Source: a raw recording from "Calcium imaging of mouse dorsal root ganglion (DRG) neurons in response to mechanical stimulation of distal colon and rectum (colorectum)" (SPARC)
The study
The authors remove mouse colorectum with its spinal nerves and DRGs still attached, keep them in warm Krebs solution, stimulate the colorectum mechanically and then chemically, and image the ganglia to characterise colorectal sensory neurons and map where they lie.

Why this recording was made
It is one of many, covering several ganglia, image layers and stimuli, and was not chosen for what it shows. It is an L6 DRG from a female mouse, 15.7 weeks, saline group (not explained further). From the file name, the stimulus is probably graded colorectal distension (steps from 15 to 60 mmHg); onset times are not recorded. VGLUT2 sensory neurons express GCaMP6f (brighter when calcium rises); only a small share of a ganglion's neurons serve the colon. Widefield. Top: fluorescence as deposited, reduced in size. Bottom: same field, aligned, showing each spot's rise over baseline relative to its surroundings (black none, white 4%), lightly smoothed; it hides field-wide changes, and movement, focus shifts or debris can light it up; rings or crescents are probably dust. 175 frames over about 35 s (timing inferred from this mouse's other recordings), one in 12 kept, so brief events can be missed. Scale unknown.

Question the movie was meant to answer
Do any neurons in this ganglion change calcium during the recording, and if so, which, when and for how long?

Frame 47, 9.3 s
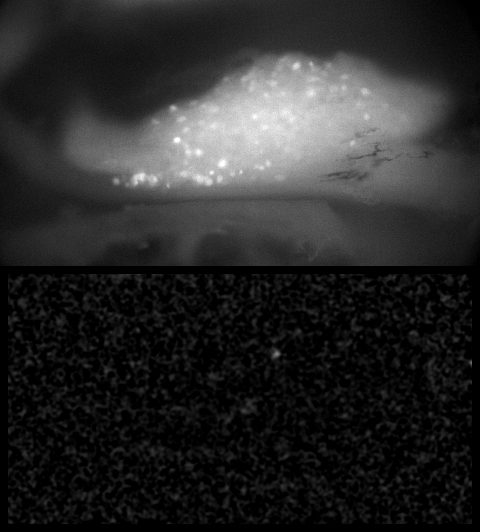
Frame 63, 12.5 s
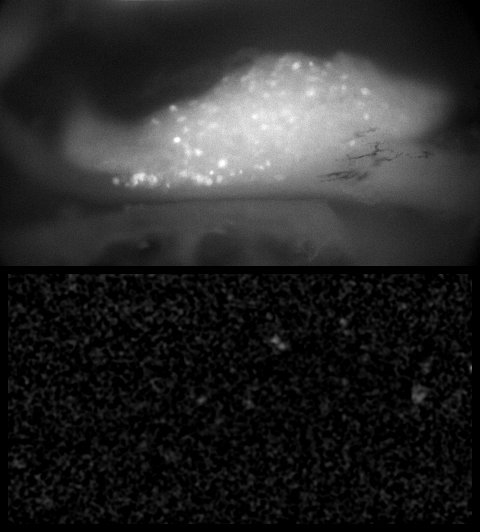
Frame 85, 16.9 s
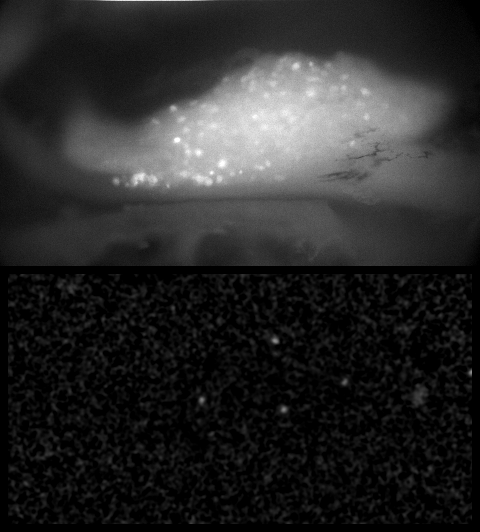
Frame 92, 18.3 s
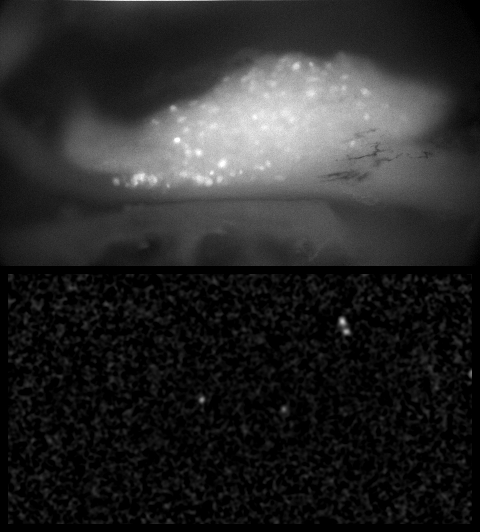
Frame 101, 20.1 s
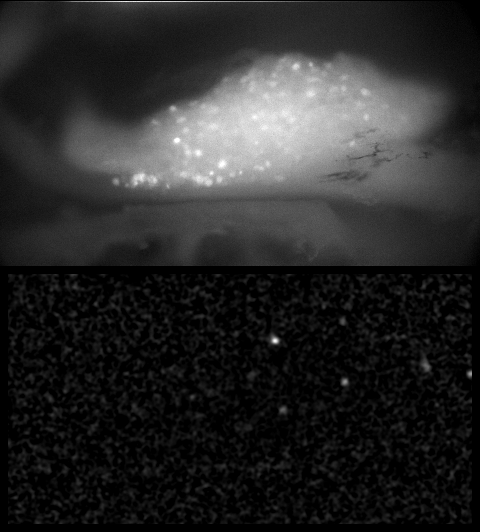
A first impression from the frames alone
One neuron follows all four tissue displacements, but its response is not graded with step number. Seen: the same compact site brightens near 5.4, 12.1, 18.6 and 25.5 s, within about half a second of each displacement, stays up for two to five seconds, and falls as or before the tissue returns. It looks brightest in the third episode (19.9 to 20.9 s), not the fourth. The time course also differs: onset, dip and plateau in the second, a slow climb in the third, early decline in the fourth. Known: stretch-sensitive colorectal afferents can respond to low pressures and adapt during a hold. Inference: a low-threshold, slowly adapting afferent that saturates or fatigues at the highest step.

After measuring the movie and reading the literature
Neuron follows four gut stretches, silent in repeat
One nerve cell in a mouse sensory ganglion brightened at all four tissue displacements that match 5-second stretches of the gut, without growing step by step, but the same cell stayed dark at all four displacements in another recording of the same ganglion.

Two things limit this finding. There is no pressure log and each step was given once per run, so saturation and fatigue cannot be tested; and the one fair repeat went against a stable response: 0 of 4 steps in lyr2_2.

Neurons serving the colon are a minority of the ganglion, and a class responding to all four steps of a 15-60 mmHg distension is already defined. In the main movie, tissue displacement shows four 5 s holds. One of 16 sites examined, at x=275, y=74, jumps above the control level at all four, 0.3-0.6 s after each onset. Hold means are 3.9, 3.8, 5.7 and 4.9%; the largest minimum-of-four in 348 control spots is 0.28%. The spot is compact with and without alignment, and it fades while displacement grows, so movement is a poor explanation. The site was chosen as the best by eye, which inflates its apparent lock; still, no shifted window on other active cells matched it.

The sizes do not follow step number overall, with step 3 above step 4 for every region size. Measured from the level just before each step, however, steps 1 to 3 do rise in order and only step 4 falls. The cell is also active before step 1 and at 34 s, without movement.

The same cell is flat in lyr2_2. The displacement has the same timing, and neighbour (80,282) passes the control level at steps 2 and 3 in both runs. Focus is not the reason: in lyr2_3, at the same plane, the cell lights up as a compact spot at 34-35 s. I had considered a reciprocal swap with the neighbour at (74,269), but that cell jumps at steps 2 and 4 in both runs, only more in lyr2_2. Three of four sites passing at two or more steps in the main run also pass at two in lyr2_2. The claim is therefore one cell and one pair of runs.

Best explanation: a distension-driven afferent with ongoing activity and labile responsiveness. Its class, its threshold, and the cause of the silence (desensitisation, gut position, contractions) are untested. Chance coincidence of ongoing bursts remains possible. Colonic nerve work gives three distensions to obtain a stable response, so run-to-run change is not surprising.

The nearest papers opened, PMC6513768 and PMC7991386, describe the class and, by caption, plot distension traces; I found no size per step or run-to-run stability in the parts read. The response is a further case of a known kind; what is left is the single-cell change between runs. The test is repeated distension at fixed focus with logged pressure.

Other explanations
(1) Fixed low-threshold slowly adapting afferent that saturates or fatigues at the top step (first reader), about 0.1: fits the main run, but 0 of 4 in lyr2_2 speaks against a fixed property; lasting desensitisation between runs could reconcile them and is untested. (2) Ongoing bursting that coincided with the steps, about 0.15: it has activity before step 1, at 34 s and throughout shear, and no response in the only fair repeat; against, 0 of 1,496 shifted windows matched, but these are non-independent and come from two movies. (3) Movement, focus or alignment artefact, about 0.03: the 0.82 correlation in step 4 is less signal with more displacement; the rise at 34 s occurs with tissue still; 348 controls are flat; focus gain within about 1%. (4) Gut contraction rather than pressure as the drive: not testable, included in the best explanation. (5) Out of focus in lyr2_2: below 0.02 after a check.

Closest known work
Nearest: PMC6513768 (opened, in part), earlier study from the same group: same steps, 791 L5-S1 colorectal neurons, 34% of L6 ones low-threshold muscular; Fig 3B caption gives distension traces; warns that GCaMP size varies between cells. PMC7991386 (opened; source): same class definition. What differs from both: size per step within one cell, and its loss in a second run; I found neither in the parts read. PMC6971316 (opened, passages): whole-nerve recordings, gives three phasic distensions to obtain a stable response, peak then sustained firing; not single cells. PMC3791392 (opened, passages): stretch-evoked calcium in nerve endings. PMC5117853 (search abstract only): skin afferents that lose responsiveness after inflammatory mediators.
Left as new: one cell's change between two runs, as a single case.

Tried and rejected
Whole-pixel phase correlation gave flip-flopping shifts because the panel had been aligned in half-pixel steps; replaced with gradient fit and unwrapping, checked at the top border; a check failed and was redone. Two neighbouring spots as one displaced cell: rejected, both are visible in lyr1_3, correlation 0.46. Reciprocal swap of the two neighbours: rejected after unmixing. Defocus in lyr2_2: rejected.
Could processing have made it? The black panel is baseline-divided and smoothed, so numbers come from the top panel; that panel is reduced in size and partly aligned, but raw and realigned traces agree and controls are flat. Keeping 1 frame in 12 gives about 5 frames/s: it can hide brief events and blur onset by 0.2 s, but cannot make seconds-long plateaus. The 15th-percentile baseline makes absolute levels relative. The site was picked by eye as the best of about 16, so its lock is partly selected. Searches for repeat-to-repeat loss gave no direct match.

